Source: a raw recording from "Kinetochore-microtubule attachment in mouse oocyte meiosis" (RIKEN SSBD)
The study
The authors examine how kinetochore-microtubule attachment stability is regulated during meiosis I in mouse oocytes, including the roles of Aurora B/C kinases, Cdk1 and the phosphatase PP2A with its regulatory subunits.

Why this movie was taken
The file name links it to Figure S3C. It is one of several live recordings of oocytes expressing different PP2A regulatory subunits (PR72, B55, B56) as fluorescent fusions, apparently to compare where they are; it was not picked for what it shows. One oocyte expresses PR72 fused to three mEGFPs (green; the file name calls it B2alpha) and H2B-mCherry (magenta, chromosomes). No drug or other treatment is stated. Left: confocal fluorescence, maximum projection of 17 planes 1.5 µm apart, so depth is lost. Right: transmitted light, middle plane only. Field 30 µm, 0.068 µm per pixel. 60 frames, about 15 min apart, 0 to 887 min; the stage at the first frame is not recorded. Jumps of the whole field are probably microscope re-centring. Images are smoothed, gamma 0.8, with one fixed contrast per channel for this movie, so weak green may be mostly background; bleaching is uncorrected. One frame is missing and black.

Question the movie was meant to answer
Where is the PR72 fusion in the oocyte relative to the chromosomes, and does its distribution change over time?

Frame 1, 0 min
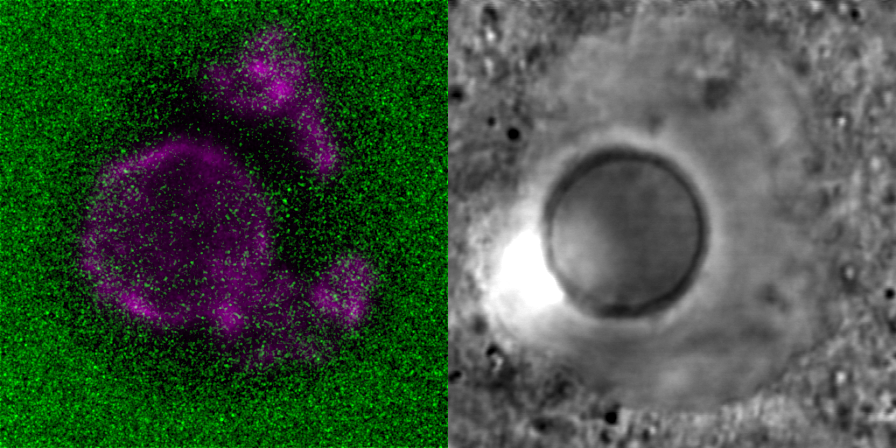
This mouse oocyte is still in prophase I, with its nucleus, the germinal vesicle, intact. Transmitted light shows a smooth nucleus, roughly 22–25 µm across, excluding the granular cytoplasm and holding one large, round nucleolus-like body about 11 µm wide. H2B-mCherry marks chromatin coating much of that body, with further clumps elsewhere in the nucleoplasm. The chromosomes are therefore not yet individualised bivalents. In other mouse oocytes, chromatin around the nucleolus marks the more developmentally competent class, though both classes can resume meiosis (PMC4016838); this rim looks uneven.

Normally, rising Cdk1 activity breaks the nuclear envelope down, the chromosomes condense, and a spindle assembles around them without centrosomes. Aurora B/C phosphorylates kinetochore proteins and destabilises microtubule attachments, while PP2A reverses such phosphorylation. PP2A's regulatory subunits help determine where it acts, so the movie asks whether PR72 gathers on chromosomes or stays away from them.

At present the PR72 fusion is mainly cytoplasmic: its grainy signal surrounds the nucleus and drops to about a quarter inside it, with no enrichment on chromatin. The intact envelope probably limits entry of this large fusion, which would keep it from the chromosomes until breakdown. Part of the weak signal may be background, and sparse specks over the nucleus could be noise or cytoplasm above or below it in the projection.

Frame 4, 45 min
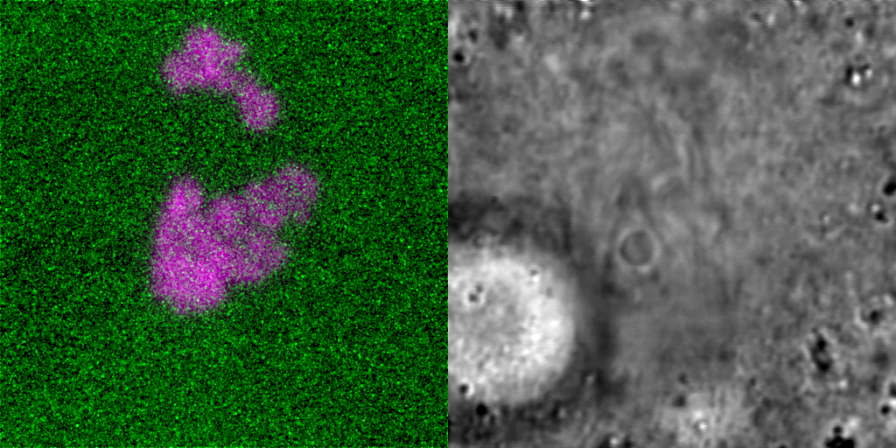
The oocyte has resumed meiosis: its germinal vesicle breaks down between 30 and 45 min, probably as rising Cdk1 activity takes apart the lamina and nuclear pores. At 30 min the envelope is still visible, though locally uneven, and the nucleolus-like body is whole. By 45 min both are gone, and cytoplasm fills the former nucleus. The small ring near the chromatin could be a nucleolar remnant or a vesicle.

The chromatin loses its rim around the nucleolus and gathers into two brighter, compact H2B-mCherry masses, one much larger. This fits chromosome condensation, with the nucleolus no longer a scaffold, but individual bivalents cannot be resolved.

The PR72 fusion stays depleted from the nucleus until 30 min, then becomes nearly uniform, supporting the envelope as its barrier. It now has access to the chromosomes but shows no clear enrichment on them; signal overlapping them may simply lie above or below in the projection.

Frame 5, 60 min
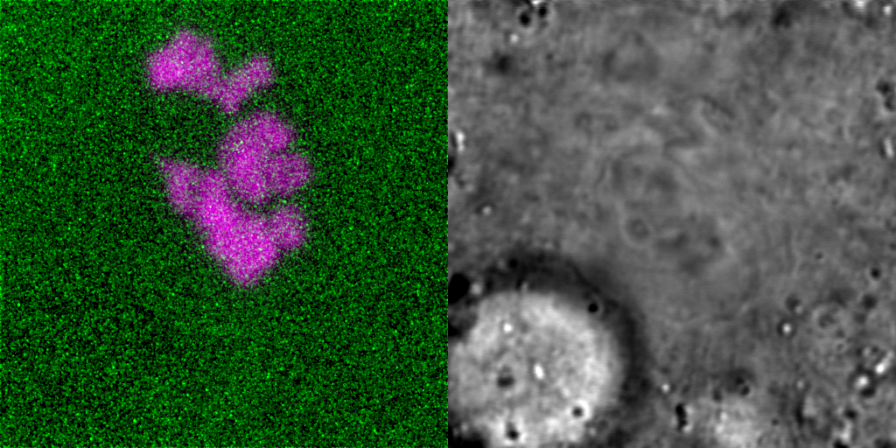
The oocyte's chromosomes are continuing to condense and are drawing together after breakdown of the germinal vesicle. The large H2B-mCherry mass has resolved into two lobed clusters with clearer notches, and the gap to the smaller group has narrowed, shortening the whole chromatin array from about 19 to 17 µm. Condensin-driven compaction probably sharpens the lobes, while newly forming microtubules, and perhaps actin, gather the clusters. Neither filament is labelled, however, and rotation of the array could change its projected outline. The lobes are probably groups of bivalents, still too crowded to separate.

The small ring now looks smaller and fainter, which fits a dissolving nucleolar remnant but equally a vesicle leaving focus. The large pale body nearby shifts by a few micrometres; it may be a vacuole, and its link to meiosis is unclear.

The PR72 fusion remains diffuse, without chromosomal foci, so access to the chromosomes has still not produced detectable recruitment.

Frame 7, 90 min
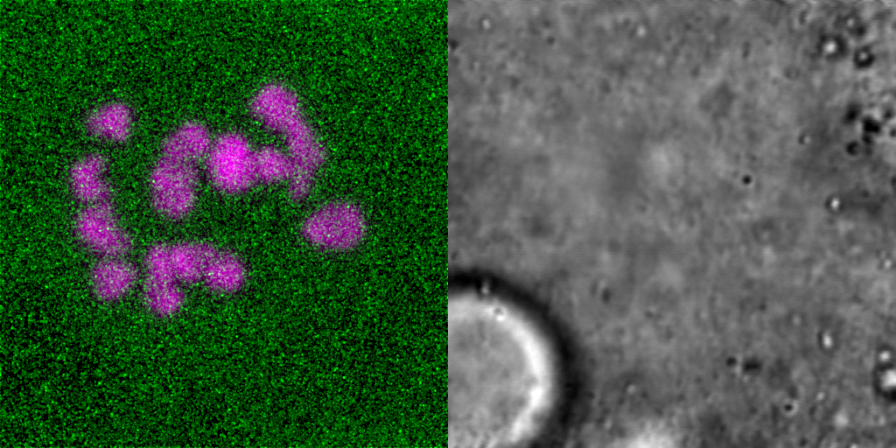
The oocyte's chromosomes are now individualising and opening out as it enters prometaphase I. By 75 min the lobed clusters have loosened into shorter rods and a separate pair of bodies. By 90 min about a dozen H2B-mCherry bodies or lobes form an open array: its long dimension is still about 19 µm, but its short one has grown from about 10 µm at 60 min to 15 µm. Continued condensation probably resolves the bivalents, although a mouse oocyte has 20, so several must still overlap. The brightest body may be such an overlap.

In other mouse oocytes, chromosomes at this stage are individualised by a growing apolar mass of microtubules before congressing into a belt about 2 h after envelope breakdown (PMC4501430). That could explain this spread, but tubulin is unlabelled and rotation may contribute. The gathering I described at 60 min was therefore transient at most, or a projection effect.

The PR72 fusion remains diffuse. Signal over the separated bivalents is no brighter than the surrounding cytoplasm, with no paired foci suggesting kinetochores, which strengthens the case against strong chromosomal recruitment so far.

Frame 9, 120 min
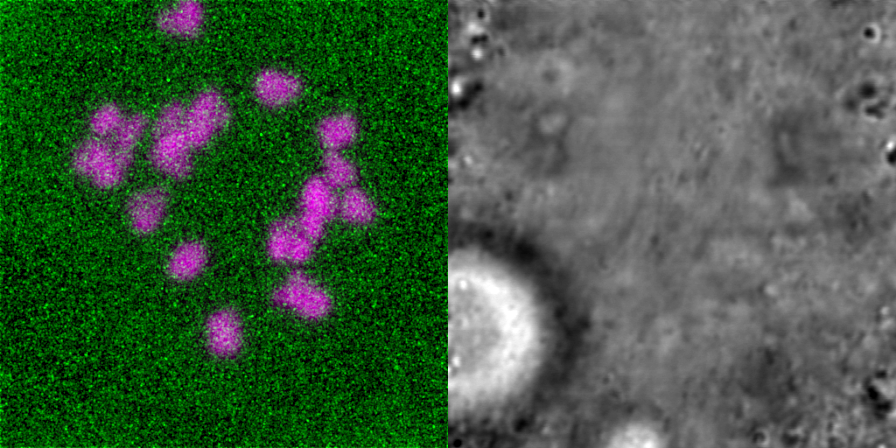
The oocyte's bivalents have spread further and now surround a chromosome-free centre, probably the outside of a growing mass of microtubules. By 105 min the joined rods have separated into compact H2B-mCherry bodies, with lobes suggesting roughly the 20 bivalents expected, although one group remains crowded. By 120 min that group has opened into an irregular column, leaving a gap about 8 µm wide. One outlying bivalent stretches the array to at least 21 µm.

A maximum projection of a fully covered ball would show chromosomes over its middle, so the empty centre favours an uneven ring, perhaps the start of the prometaphase belt described in other mouse oocytes. The transmitted-light cytoplasm there is smooth and nearly free of granules, which fits organelle exclusion by a spindle, but the former nucleus was already clear.

The PR72 fusion stays diffuse, enriched neither on the now well-separated bivalents nor in the presumed spindle region.

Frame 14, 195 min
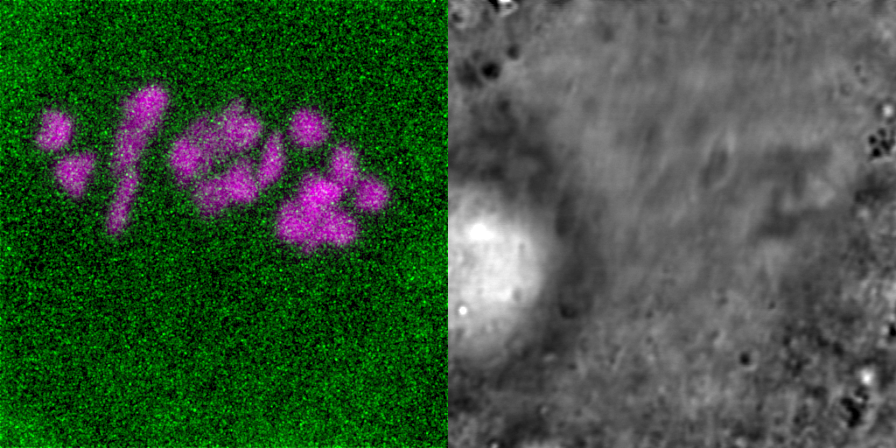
The oocyte's chromosome ring is collapsing into a narrower band, probably as the microtubule mass becomes a bipolar spindle. The H2B-mCherry array goes from about 20 by 24 µm to 23 by 11 µm, and its open centre closes by 150–165 min. A tilting ring could contribute, but individual bivalents also change shape. Compact at 120 min, some lengthen from 165 min, and by 180 min rods lie across the band. The longest, about 10 µm, may be a bivalent pulled by kinetochores facing opposite poles, or several bivalents overlapping end to end. The rods and band turn together by roughly 25° between 180 and 195 min, as one connected structure would, and faint transmitted-light striations run broadly parallel to the rods, fitting spindle fibres. Several bivalents remain compact and scattered, so alignment is incomplete.

The PR72 fusion forms no kinetochore foci. From 165 min its signal appears slightly weaker around the chromosomes than toward the field edges, suggesting partial exclusion from the presumed spindle, though close to background.

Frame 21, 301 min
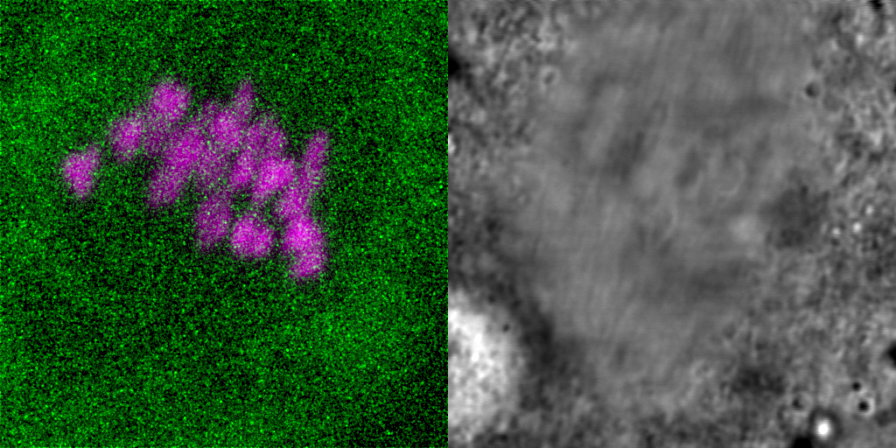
The oocyte's bivalents are lining up across the presumed bipolar spindle, but alignment is still incomplete. From 210–226 min several H2B-mCherry bodies become parallel rods that follow the faint fibre-like striations, as expected if sister-kinetochore pairs are pulled toward opposite poles. Individual bodies leave the band toward one spindle end at 241 and 286 min. By 301 min the group is more compact, about 20 µm long instead of 23–24 µm, with one outlier at its edge. These excursions probably reflect attachments being made, lost and corrected, with Aurora B/C and PP2A as plausible regulators, though tilt could contribute. The 10 µm rod seen at 195 min does not persist, so it was probably overlapping bivalents or a transient stretch. No two sets separate, so anaphase has not begun.

The PR72 fusion is now more clearly weaker within the granule-poor spindle region and stronger in the flanking cytoplasm, supporting partial exclusion. It still forms no foci on chromosomes or kinetochores.

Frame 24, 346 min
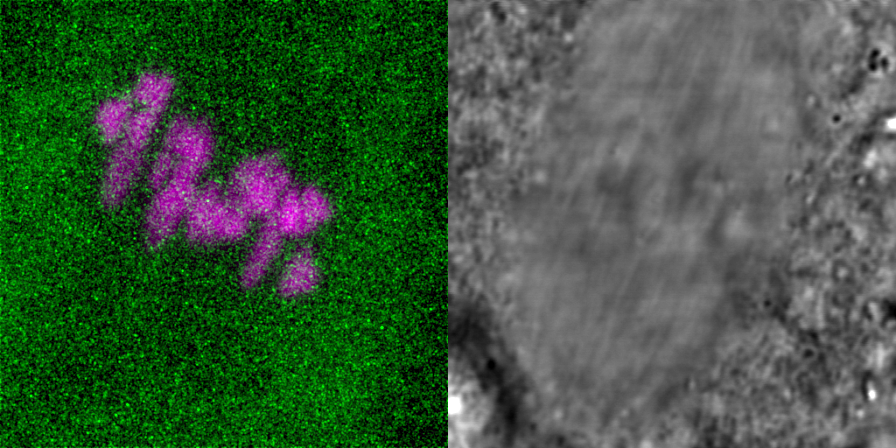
The oocyte is still aligning its bivalents and remains in late prometaphase or early metaphase I: H2B-mCherry shows a staggered band, with no two sets moving apart. The outlier seen at 301 min rejoins its neighbours by 331 min, while at the other end a chain of three bodies at 316 min rearranges to leave one lagging at 346 min. Several bivalents are now distinct parallel rods, up to about 7 µm long, though some may be overlapping pairs. They follow the transmitted-light striations, which are clearer and run through a granule-poor zone tapering toward one end. This strengthens the case for a bipolar spindle pulling on homologous kinetochores. The band lies obliquely to the fibres rather than square across them, so the bivalents probably still sit at different positions along the spindle, although tilt could contribute.

The PR72 fusion remains diffuse and somewhat weaker in the spindle region. Scattered specks over chromatin do not persist as kinetochore foci, so alignment brings no detectable recruitment.

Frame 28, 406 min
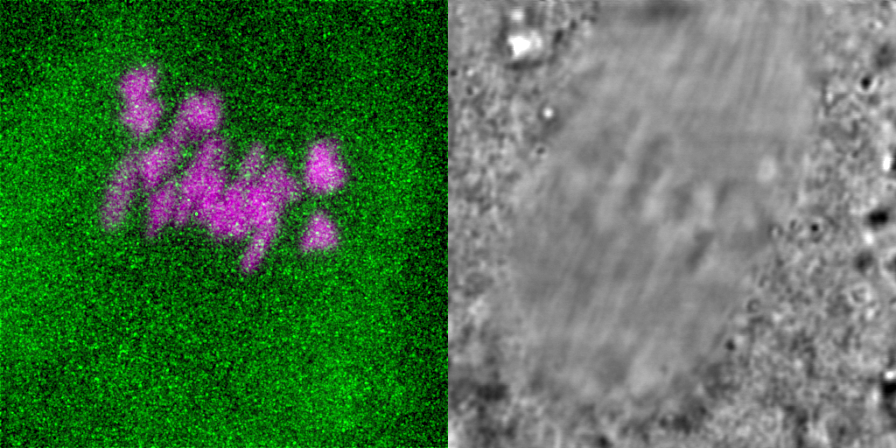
The oocyte is still in late prometaphase or early metaphase I, with some bivalents apparently held stably while others keep moving. One slender H2B-mCherry rod projecting toward a spindle pole persists throughout, parallel to the fibres, as expected of a bivalent under opposing pull. In contrast, the two-lobed body at one end of the band turns crosswise to the fibres by 376 min and back along them by 406 min, while remaining poleward of its neighbours. At the other end, the laggard meets its neighbour at 361 min, then separates until the two lie about 4 µm apart along the spindle. They may be two bivalents or prematurely separated homologues; without kinetochore labels I cannot tell. The band is less oblique and by 391–406 min lies nearly square to the fibres, but no two sets separate.

Clear striations run through the tapering, granule-poor zone, strengthening the spindle interpretation. The PR72 fusion is brighter everywhere at 406 min, but transmitted light brightens at the same moment, so this is probably an imaging fluctuation. Its depletion from the spindle relative to the flanking cytoplasm, about 30%, is unchanged, with still no kinetochore foci, so it is probably partly excluded from the spindle rather than recruited.

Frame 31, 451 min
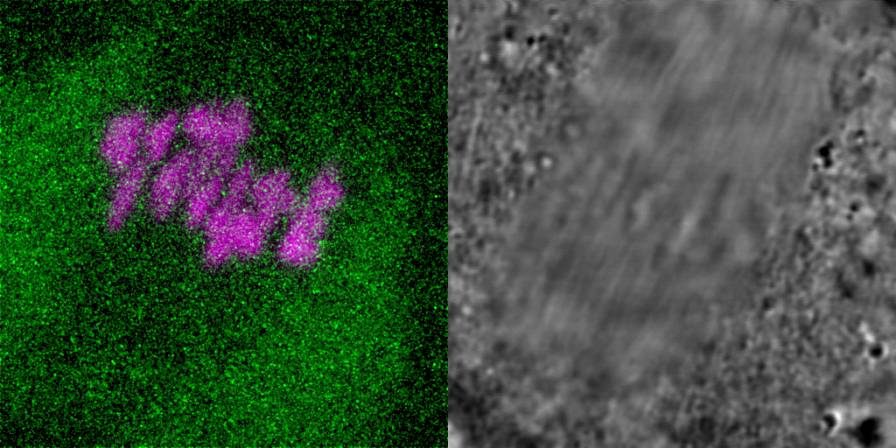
The oocyte is bringing its stragglers into a more orderly metaphase I plate, but it has not entered anaphase. The two bodies at one end, about 4 µm apart at 406 min, close up by 436 min and form a continuous rod by 451 min. This weakens the idea of prematurely separated homologues and better fits two bivalents converging or one strongly stretched bivalent. At the other end, the poleward two-lobed body draws level with its neighbours by 451 min, and the slender poleward rod shortens from 421 min until it no longer stands out. The H2B-mCherry band stays nearly square to the striations and becomes only slightly shallower along the spindle, by about 10%, with many parallel rods. Probably more kinetochore pairs have balanced attachments, though spindle rotation could contribute.

The PR72 fusion remains depleted across the chromosomes and spindle region and stronger in flanking cytoplasm. Improved alignment still produces no kinetochore foci, so its distribution is essentially unchanged.

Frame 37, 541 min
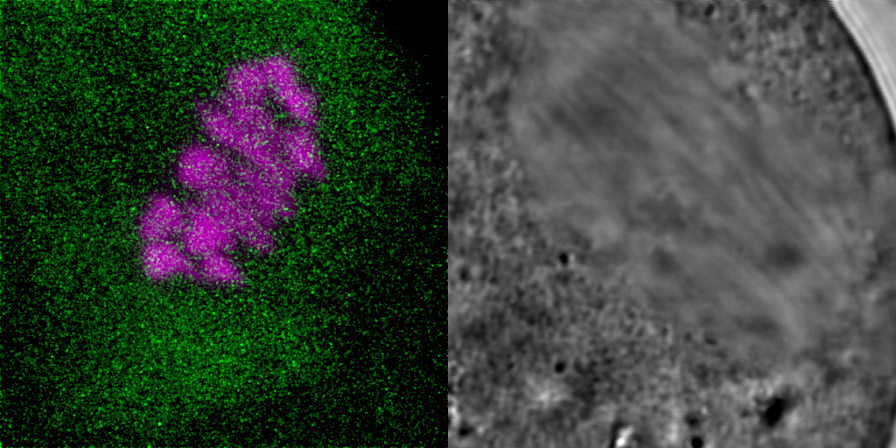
The oocyte is turning its whole metaphase I spindle, faster and faster. The striations and the H2B-mCherry plate swing together by roughly 100°: by about 5–10° per interval until 496 min, then by about 30° in each of the last two intervals. The oocyte edge enters the chromosome-centred view at about 496 min and stays on the same side until 526 min while the fibres turn, so whole-cell rotation alone does not explain this. In other mouse oocytes, actin moves the spindle outward before polar-body formation. One spindle end points toward the cortex at 496–511 min, then swings away.

The two bodies at one end separate into a round body and a rod by 496 min, favouring two bivalents. The plate becomes compact by 526 min but looks staggered again at 541 min, through tilt or unstable alignment. Anaphase has not begun.

The PR72 fusion remains cytoplasmic and spindle-depleted, at about half the flanking level by 526 min, without kinetochore foci. Signal drops almost to nothing outside the oocyte, so the weak cytoplasmic signal comes from the cell, though autofluorescence may contribute.

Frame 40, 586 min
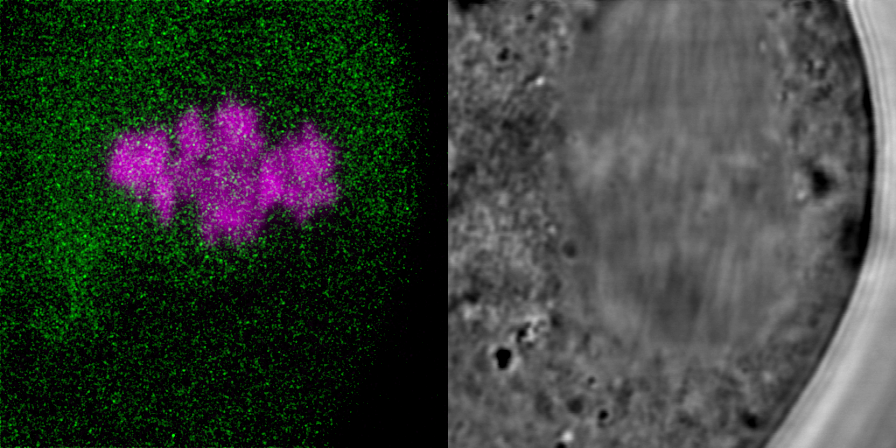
The oocyte turns its metaphase I spindle further and then slows, leaving the fibres roughly parallel to the nearest cortex, with neither end pointing at it. Striations and H2B-mCherry plate swing together by another 50–60°, mostly by 571 min and by 10° or less in the last interval. The oocyte edge shifts the same way around the spindle by nearly 30°, so whole-cell rotation may account for up to half, alongside probable actin-driven movement.

The plate narrows to a compact band close to square to the fibres at 571 min, so the staggering at 541 min was at least partly tilt. By 586 min some bivalents protrude toward opposite poles. This may reflect renewed tilt, stretching or unstable alignment; without two separate sets, it is not evidence of anaphase.

The PR72 fusion still forms no kinetochore foci. It is weak in one spindle half, but that zone continues into granular cytoplasm beyond the spindle tip, and the other half is less depleted. Cell curvature and projected depth therefore probably contribute, weakening the case for simple spindle exclusion.

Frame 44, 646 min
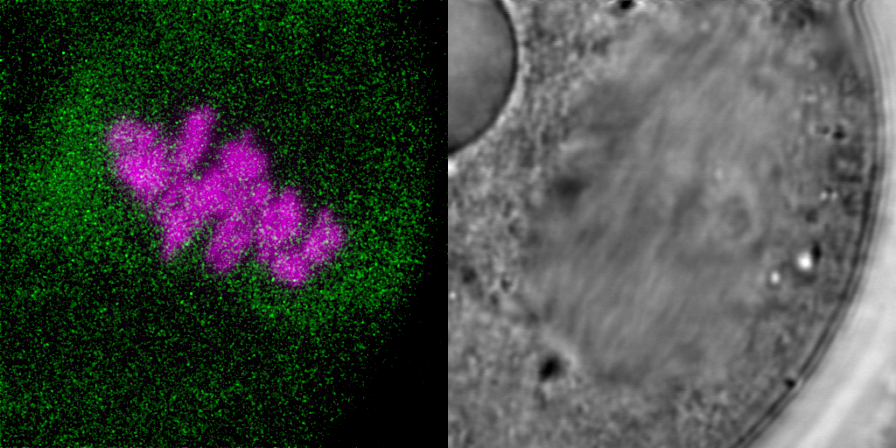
The oocyte is still in metaphase I, about 10 h after germinal vesicle breakdown, and its spindle is still turning, now more slowly. Fibres and H2B-mCherry plate swing together by about 20–25° between 586 and 646 min, most of it before 616 min. The cortex shifts the same way around the spindle by about 12°, so turning of the whole cell could explain roughly half of this; actin-driven forces are a plausible cause of the rest. One end now leans slightly toward the cortex, but the chromosomes come no more than about 0.5 µm closer to it. A large vacuole comes into view on the side of the spindle away from the cortex and draws nearer.

Many bivalents become clearer as rods parallel to the fibres, as balanced opposing tension would produce. The two bodies separate at one plate edge at 616 min rejoin their neighbours by 646 min, and the plate, broad at 616 min, narrows again. No two sets separate.

The PR72 fusion is brightest in the cytoplasm beside both plate ends and weak in both spindle halves. This depleted zone has turned with the fibres, restoring some support for partial exclusion, though one side still fades into the cytoplasm beyond. Kinetochore foci remain absent.

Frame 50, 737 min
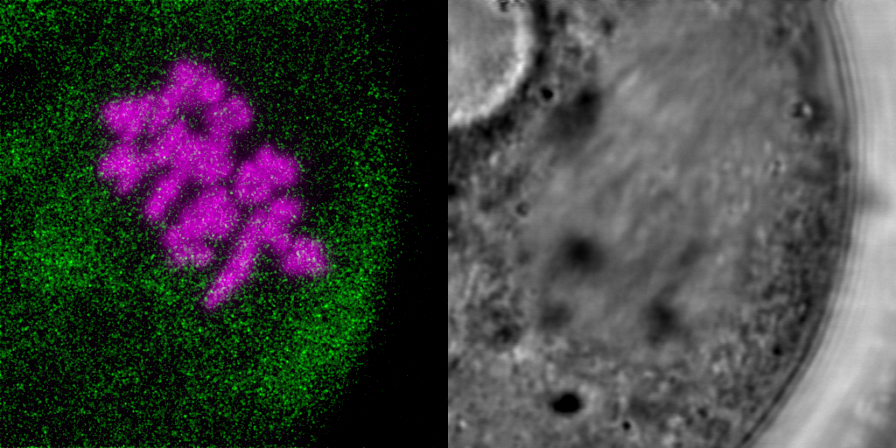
The oocyte is still holding in metaphase I, now about 11.5 h after germinal vesicle breakdown, and its plate is becoming broader and less compact. The H2B-mCherry plate turns by another 20°, spread between 646 and 722 min, with the fibres following roughly. By 737 min it has broadened along the spindle from about 8 to 11 µm, with gaps opening inside it. Its width across the spindle hardly changes, so tilt probably contributes, but individual bodies also move. A two-lobed body at the cortex-facing plate edge divides into two about 5 µm apart by 677 min; the upper part then rejoins the plate. This could be separated homologues or two bivalents. Nearby, a rod extends to nearly 10 µm along the fibres at 722 min, perhaps a stretched bivalent or overlapping ones.

No two sets have separated toward the poles. In another study, mouse oocytes of the surrounded-nucleolus class reached anaphase I after about 8 h of culture (PMC4016838), so unstable attachments may be prolonging checkpoint signalling here, though strain, imaging or PR72 expression could also delay it.

The PR72 fusion remains enriched in cytoplasm near the cortex-facing plate end; the opposite patch becomes more diffuse by 722 min. Kinetochore foci remain absent.

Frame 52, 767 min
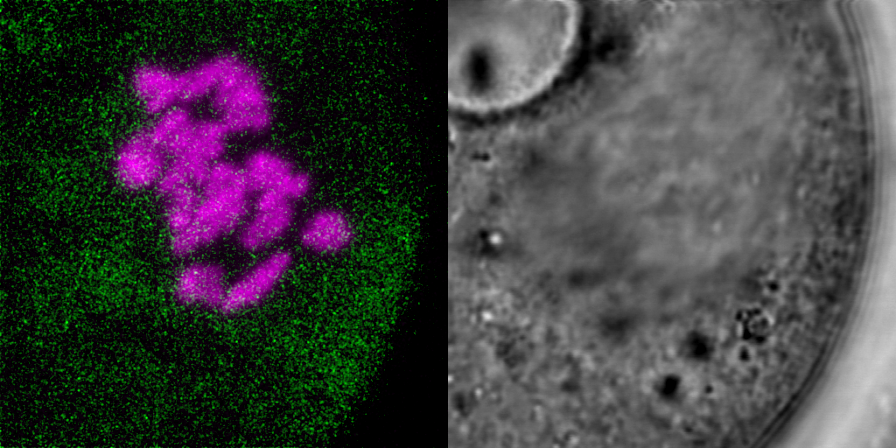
The oocyte is still in metaphase I, about 12 h after germinal vesicle breakdown. Its plate is opening up without entering anaphase, probably in part because the spindle is tilting toward the viewer. By 752 min the round H2B-mCherry body at the cortex-facing edge has detached from the plate. By 767 min a second round body and a rod have also separated there, while gaps widen within the plate. The array broadens along the spindle from about 11 to 13 µm but not across it, as a disc turning its face to the viewer would; free scattering would widen it both ways. These pieces lie in different directions, with no two sets heading to opposite poles.

The nearly 10 µm rod now resolves into a free rod about 6 µm long and bodies left behind, so it was more probably overlapping bivalents than one stretched bivalent, although late separation of homologues remains possible. The striations have become mottled by 767 min, which fits tilt or a different focal plane; unstable attachments, weakening cohesion or microtubule disorganisation remain alternatives.

The PR72 fusion remains cytoplasmic and depleted around the chromosomes, but its patch near the cortex is more diffuse; redistribution, tilt and bleaching cannot be distinguished. The detached bodies carry no kinetochore foci.

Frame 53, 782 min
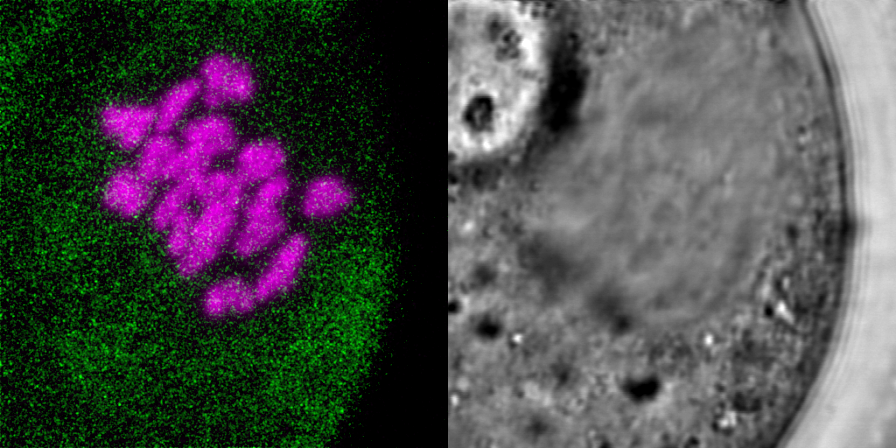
The oocyte's metaphase plate has opened further into individual chromosomes, still without anaphase. The arch of chromatin at the plate end away from the cortex has separated into a triangular body, a rod and a lobed body, and about 15 H2B-mCherry bodies or lobes can now be distinguished. The round body, the rod and its neighbour remain detached at the other end, so their separation was not momentary. No two sets move poleward.

Several rods still share one orientation, which suggests that a common spindle axis and some opposing pull persist. The granule-poor zone now looks broad and rounded, with mottling instead of clear fibres, and the array is rounder but no wider across. A tilted plate seen more face-on would do all of this and is the likelier reading; unstable attachments or a weakening spindle could add some scatter, and cohesion loss is not established.

The PR72 fusion remains stronger in cytoplasm near the cortex and weak around the chromosomes and one spindle side. Even these well-separated bodies carry no kinetochore foci.

